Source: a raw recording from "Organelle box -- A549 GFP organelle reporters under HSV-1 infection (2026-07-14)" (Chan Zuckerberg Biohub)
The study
Live human lung adenocarcinoma A549 cells, each well carrying one GFP-tagged organelle marker, are left uninfected or infected with mCherry-tagged herpes simplex virus 1 (HSV-1) at MOI 3 and imaged every 3 h on a spinning-disk confocal.

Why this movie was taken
It is one uninfected control field (well A1) of 16 control and 32 infected fields with this marker, collected systematically for comparison, not chosen for an event. Top left: GFP-tagged NCLN, an endoplasmic reticulum marker, as a maximum projection that may not span the cells' whole depth. Top right: label-free phase reconstructed from brightfield, one plane. Bottom left: the viral mCherry channel, one plane. Bottom right: Hoechst (DNA), one plane. Seven frames, 0 to 18 h, timed from virus addition to the infected wells; 0.351 µm per pixel. Fluorescence is reduced in size, with gamma 0.7 and fixed contrast; the brightest parts can saturate. Bleaching, drift and focus are uncorrected. Cells can move, divide or detach unseen between frames, and single planes can miss nuclei out of focus. Fields of one well may overlap and are not independent replicates.

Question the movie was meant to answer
Without infection, do the NCLN-GFP signal, cell shape and number, nuclei and mCherry channel change over 18 h, and if so how?

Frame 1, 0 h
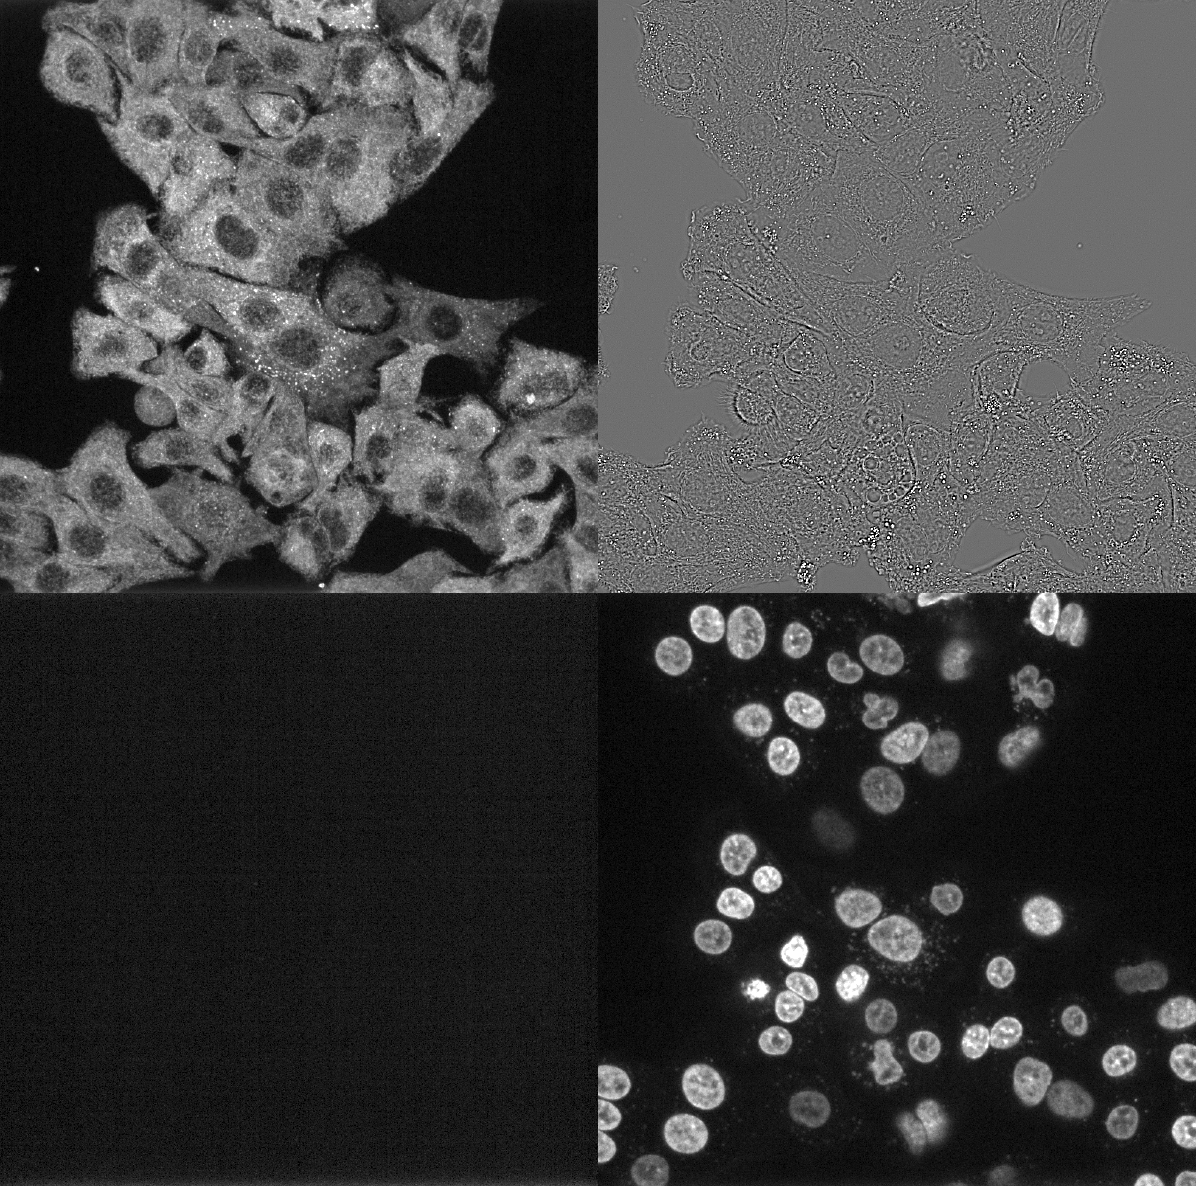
These A549 cells are an adherent epithelial line growing as patchy, cohesive islands with spread margins along open substrate. NCLN (nicalin) is an ER membrane protein, known from other work to join TMEM147 and NOMO in a complex at the translocon that helps insert multi-spanning membrane proteins. Its GFP tag therefore reports ER distribution and reporter abundance. HSV-1 replicates in the nucleus and draws on host membranes, so this uninfected well shows what growth, crowding and repeated imaging do alone.

At the start, the ER fills the cytoplasm around darker nuclei, with modest cell-to-cell differences in NCLN signal. A large central cell or adjacent pair carries many NCLN-GFP puncta, and Hoechst specks surround its large nucleus; these may be lysosomes holding dye or autofluorescent material, though neither is identified here.

Roughly 60 nuclei are visible, mostly smooth and oval with textured chromatin, but varying in size. A few are lobed, one in a vacuolated cell whose vacuoles probably indent it. One rounded cell has compact, ragged, bright chromatin, either early mitosis or apoptosis; later frames might decide. Faint nuclei probably lie off the focal plane. The mCherry channel shows only background, as expected without virus.

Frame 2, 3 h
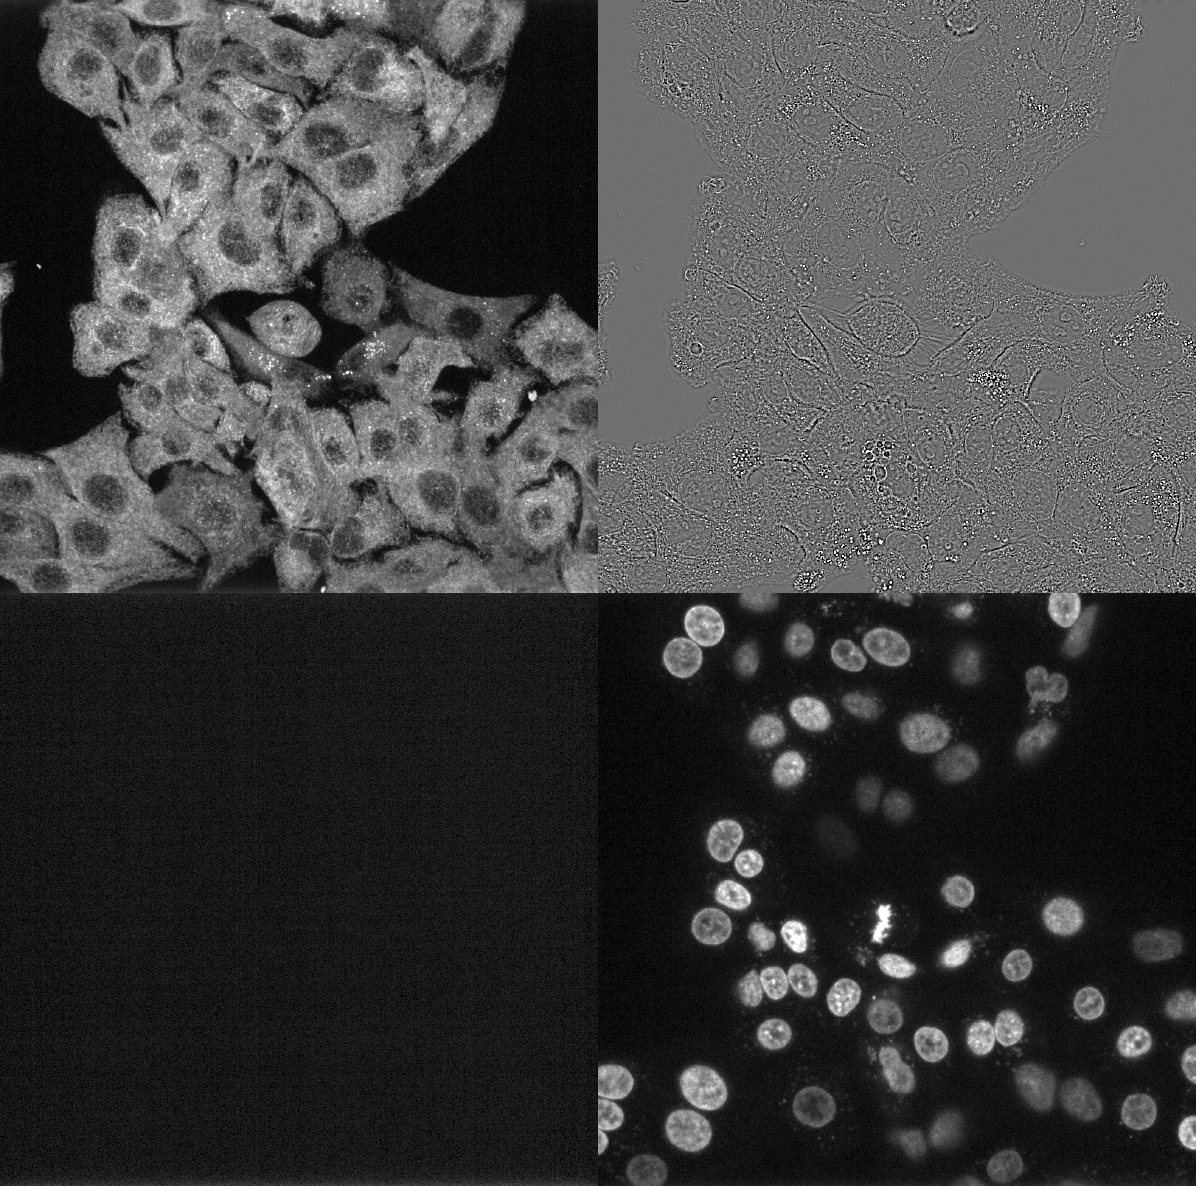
The control population is proliferating. In the central group, the two large neighbouring nuclei from 0 h have given way to a rounding cell with a compact, edge-on metaphase plate and two slender cells with small, bright nuclei. The simplest reading is that one parent has divided while its neighbour is still in mitosis. Both slender cells carry NCLN-GFP puncta, so the daughters probably inherited these bodies. Gaps and fine radial fibres suggest that cells here pulled in their margins while staying tethered to the substrate, as mitotic cells commonly do.

Two more divisions probably finished unseen. Just above this group, two smaller cells with faint nuclei occupy the place of one larger cell. In the upper-left part of the island, one very large oval nucleus has been replaced by two smaller ones in cells now separated by a fresh gap. The rounded cell with ragged chromatin is gone and its cluster holds about one extra nucleus, which favours early mitosis over apoptosis.

The vacuolated cell persists with an indented nucleus. ER signal elsewhere is broadly unchanged and mCherry remains at background. Nuclear Hoechst signal is already about a quarter lower, which dye loss, bleaching or softer focus could cause without any change in DNA.

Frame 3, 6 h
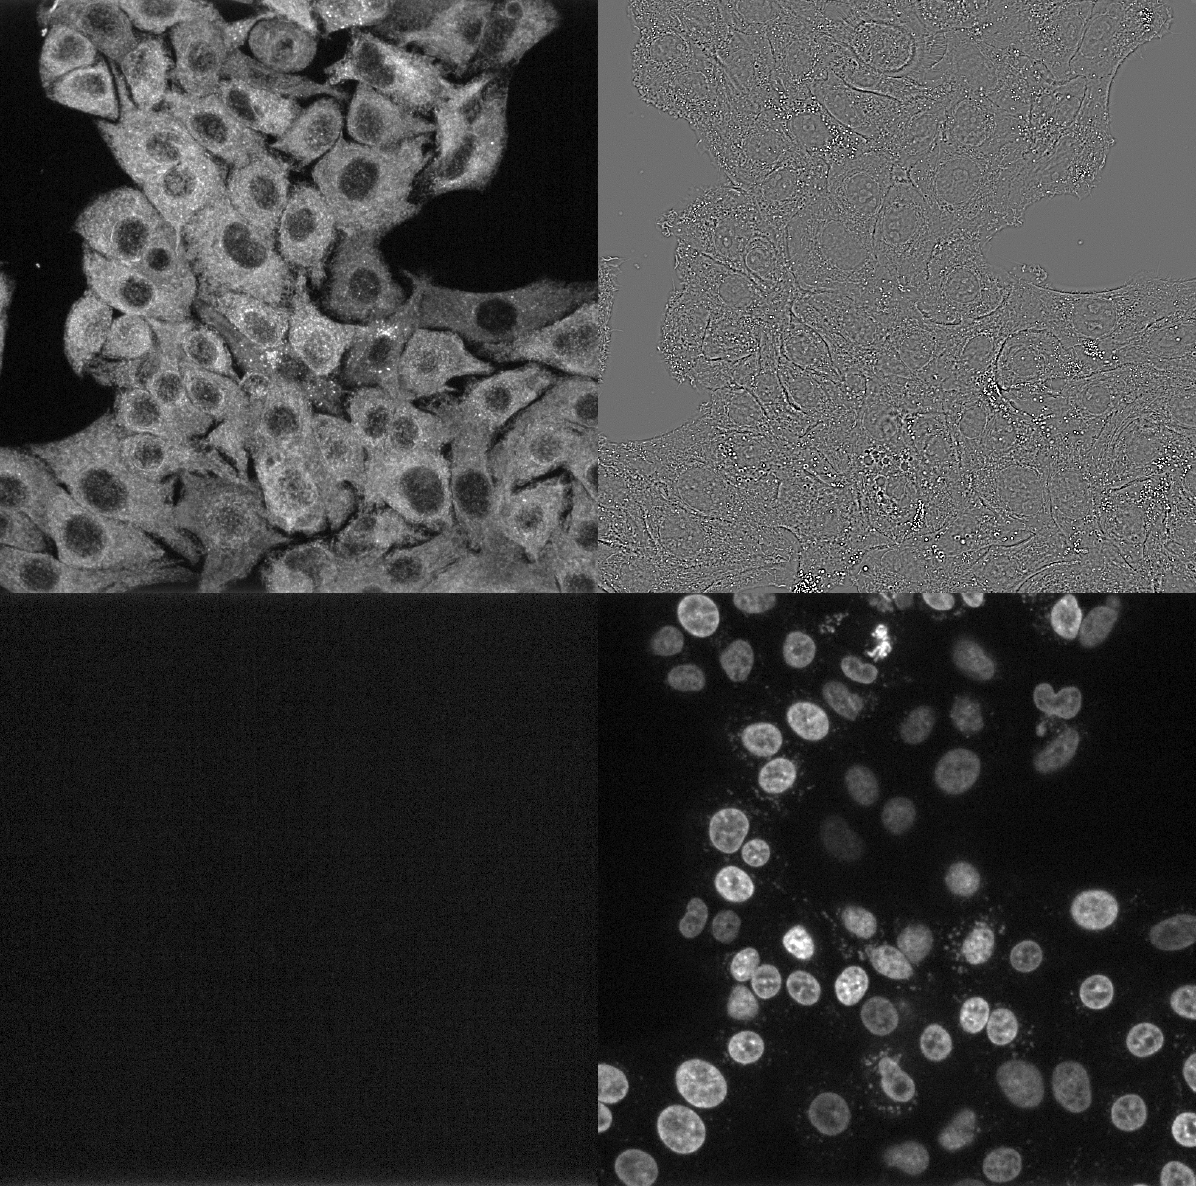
The control cells keep dividing, and the earlier mitosis has completed normally. Where the metaphase plate lay, two neighbouring cells now have ordinary interphase nuclei and NCLN-GFP filling the cytoplasm around them. The two slender cells beside them still carry NCLN-GFP puncta, but their nuclei are larger and less intensely Hoechst-stained, consistent with chromatin decondensing after division. As these cells respread, the gaps between them have largely closed.

New divisions probably occurred at two places along the left margin, where pairs of smaller nuclei have each replaced one larger nucleus, and in the upper island, where one of two large nuclei has given way to two smaller ones. Near the top, a large nucleus has become bright, irregular condensed chromatin in a rounded cell, most likely prometaphase.

The faint pair inferred to be daughters at 3 h has enlarged nuclei, supporting that reading. The lobed nucleus persists with a small DNA body nearby, possibly a micronucleus. ER signal elsewhere is broadly stable, and mCherry stays at background.

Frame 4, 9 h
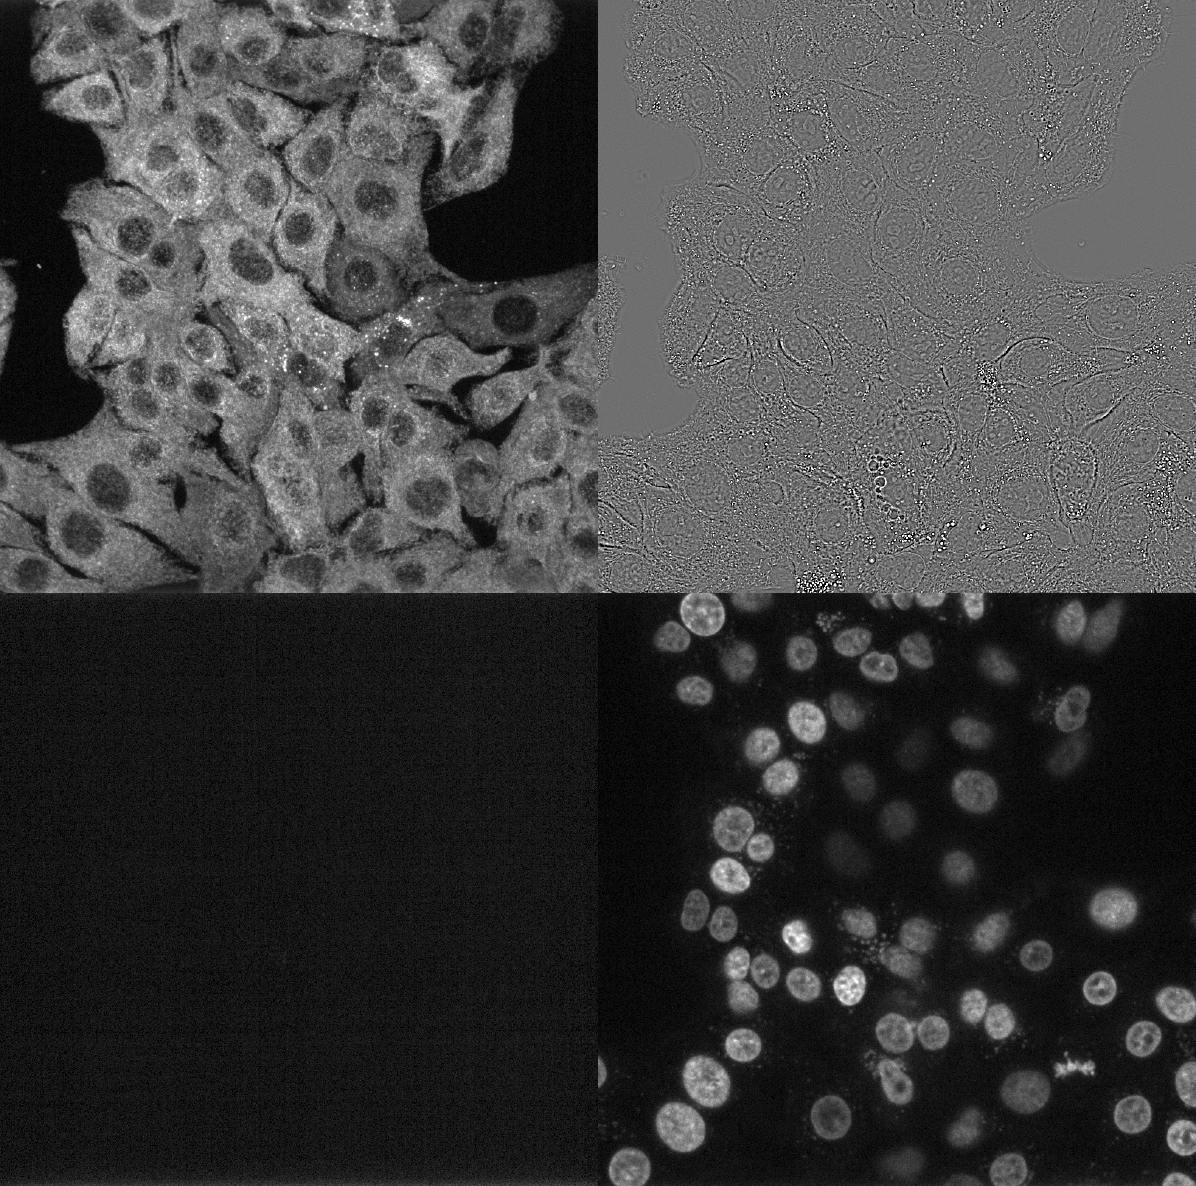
The uninfected cells are still cycling. Near the lower right, the large elongated nucleus from 6 h has been replaced by a ragged, edge-on metaphase plate. Its cell has rounded and narrowed, opening gaps beside its neighbours. NCLN-GFP remains around a darker central zone, consistent with the mitotic ER being kept largely clear of the spindle and chromosomes, as known from other cells.

Near the top, the presumed prometaphase has resolved. Three interphase nuclei now occupy the area that held the condensed chromatin and one bean-shaped nucleus, so division probably succeeded.

The two puncta-bearing slender cells have respread further. In the right-hand one, NCLN-GFP puncta extend outward along the broader cytoplasm, probably carried with it as it flattens. The lobed nucleus looks more oval and creased, and its possible micronucleus is no longer distinct; rotation or focus could explain both.

One upper-right cell has brighter ER signal, perhaps because it thickened or overlaps a neighbour. Elsewhere NCLN-GFP is broadly stable, and mCherry remains at background.

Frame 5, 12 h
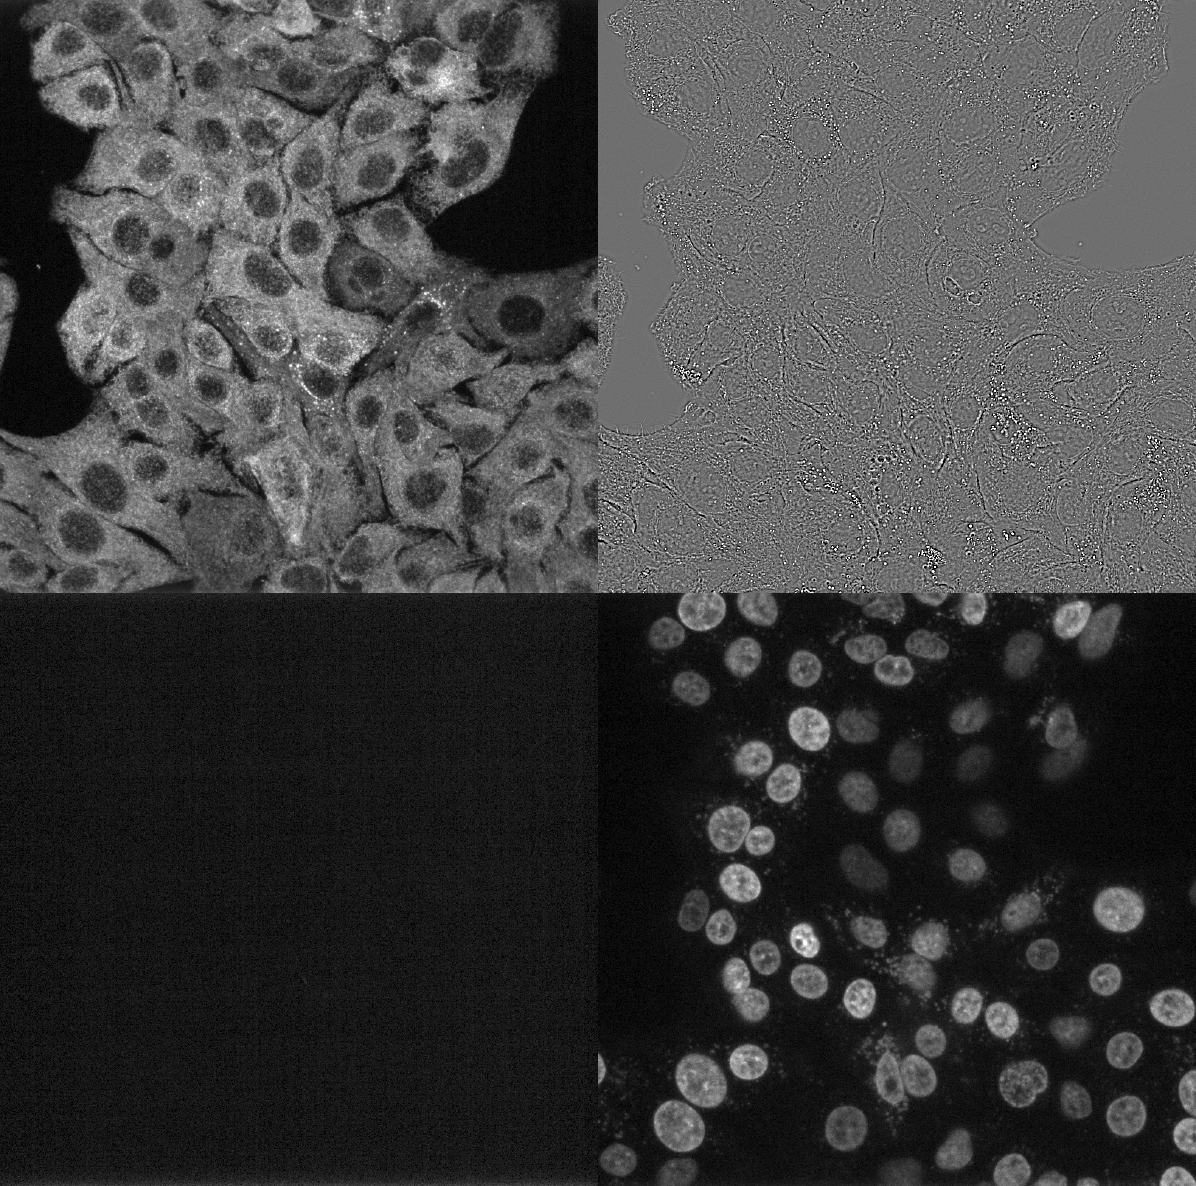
The control cells keep dividing as the layer tightens. The lower-right metaphase has completed: two modest interphase nuclei lie on either side of the former plate, along the axis expected for its spindle, and each has NCLN-GFP-filled cytoplasm around it. In the upper island, beside the open substrate, one large cell has become two smaller cells with faint nuclei, almost certainly another division completed unseen. At the lower-left edge, two smaller nuclei with a cleft in the ER signal between them replace one larger nucleus, probably a further division. Just left of the new lower-right daughters, a formerly smooth nucleus now has coarse, clumped chromatin and a notched edge. The ER still borders a dark nuclear area, so this is probably prophase with the envelope intact.

The long-lived vacuolated cell has narrowed to a tapered form with brighter ER signal and a pinched nucleus, perhaps from contraction or crowding by neighbours; stress is possible, but it remains attached. Another cell, with dim NCLN-GFP, has gained vacuole-like bodies beside its nucleus. In the right-hand slender cell, puncta and Hoechst specks now flank the nucleus, weakly supporting a shared lysosomal or autofluorescent origin. A small DNA body is again distinct beside the creased upper-right nucleus, so its absence at 9 h was probably a matter of focus or rotation. Elsewhere ER is broadly stable and mCherry stays at background.

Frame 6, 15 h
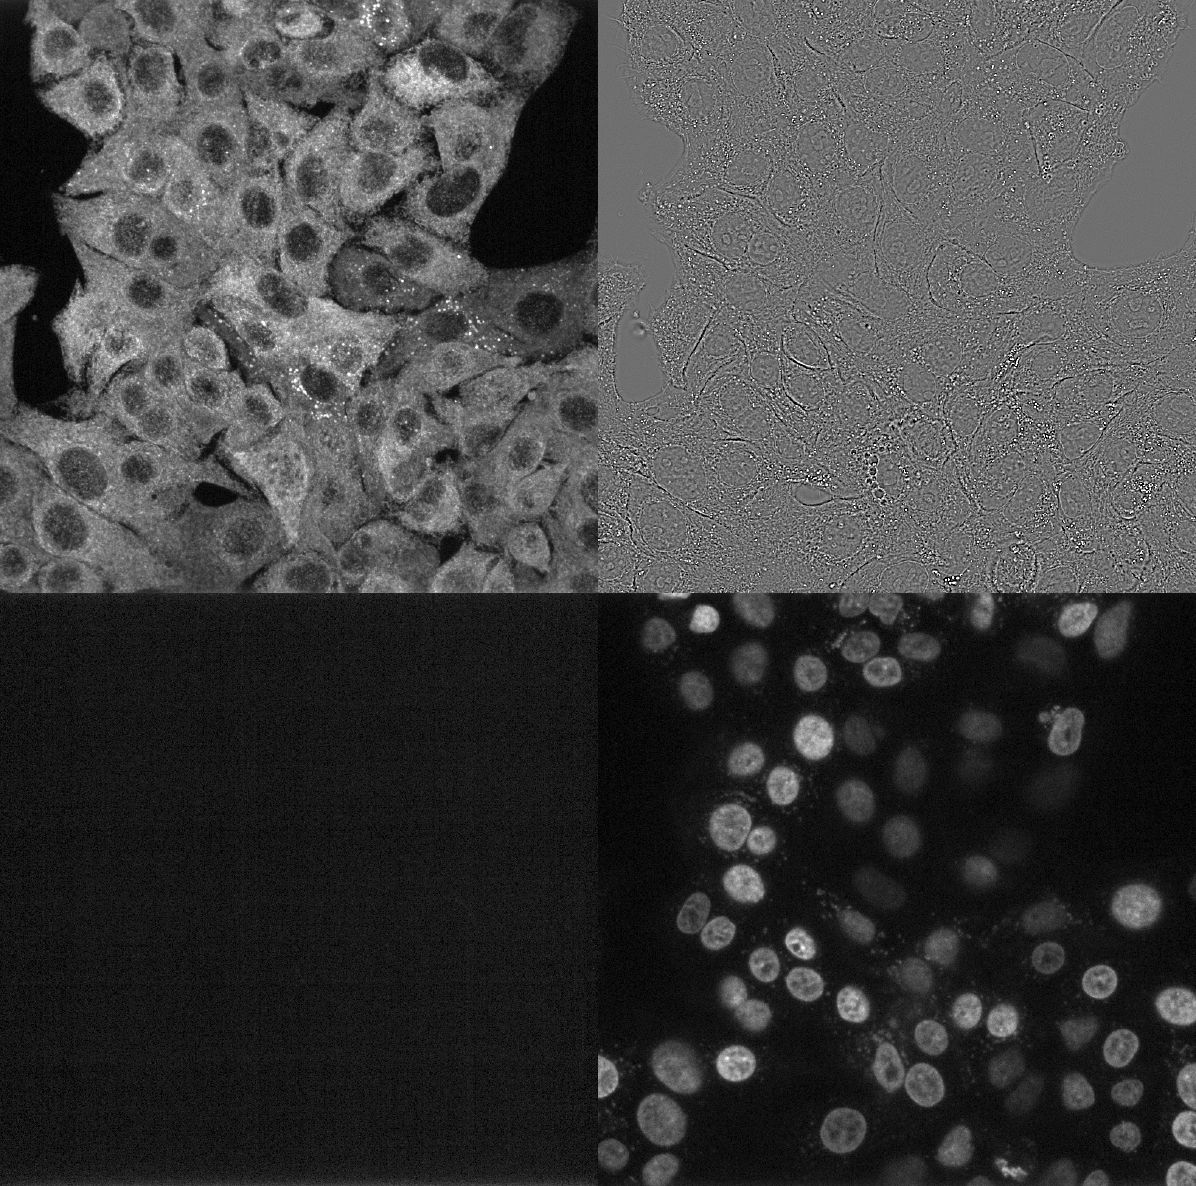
The control cells keep dividing and spreading into open substrate. The coarse-chromatin nucleus from 12 h has been replaced by two smaller, fainter ones in neighbouring cells, supporting the prophase reading. To its lower right, two small nuclei replace one, probably another division. At the lower edge, an oval nucleus has condensed into a ragged chromatin mass in a rounded cell, consistent with prometaphase or metaphase. A compact, bright nucleus at the upper left may be a new daughter.

Cells bordering both open areas have advanced, narrowing the left channel, while a small gap has opened between cells below.

The two slender cells' NCLN-GFP puncta are more numerous or easier to see, and more dispersed. The dim cell has lost its vacuole-like bodies, so these were transient or left focus, and it now shows puncta. The tapered vacuolated cell remains attached, arguing against rapid death. A creased upper-right nucleus has small DNA bodies beside it, possibly micronuclei. mCherry stays at background.

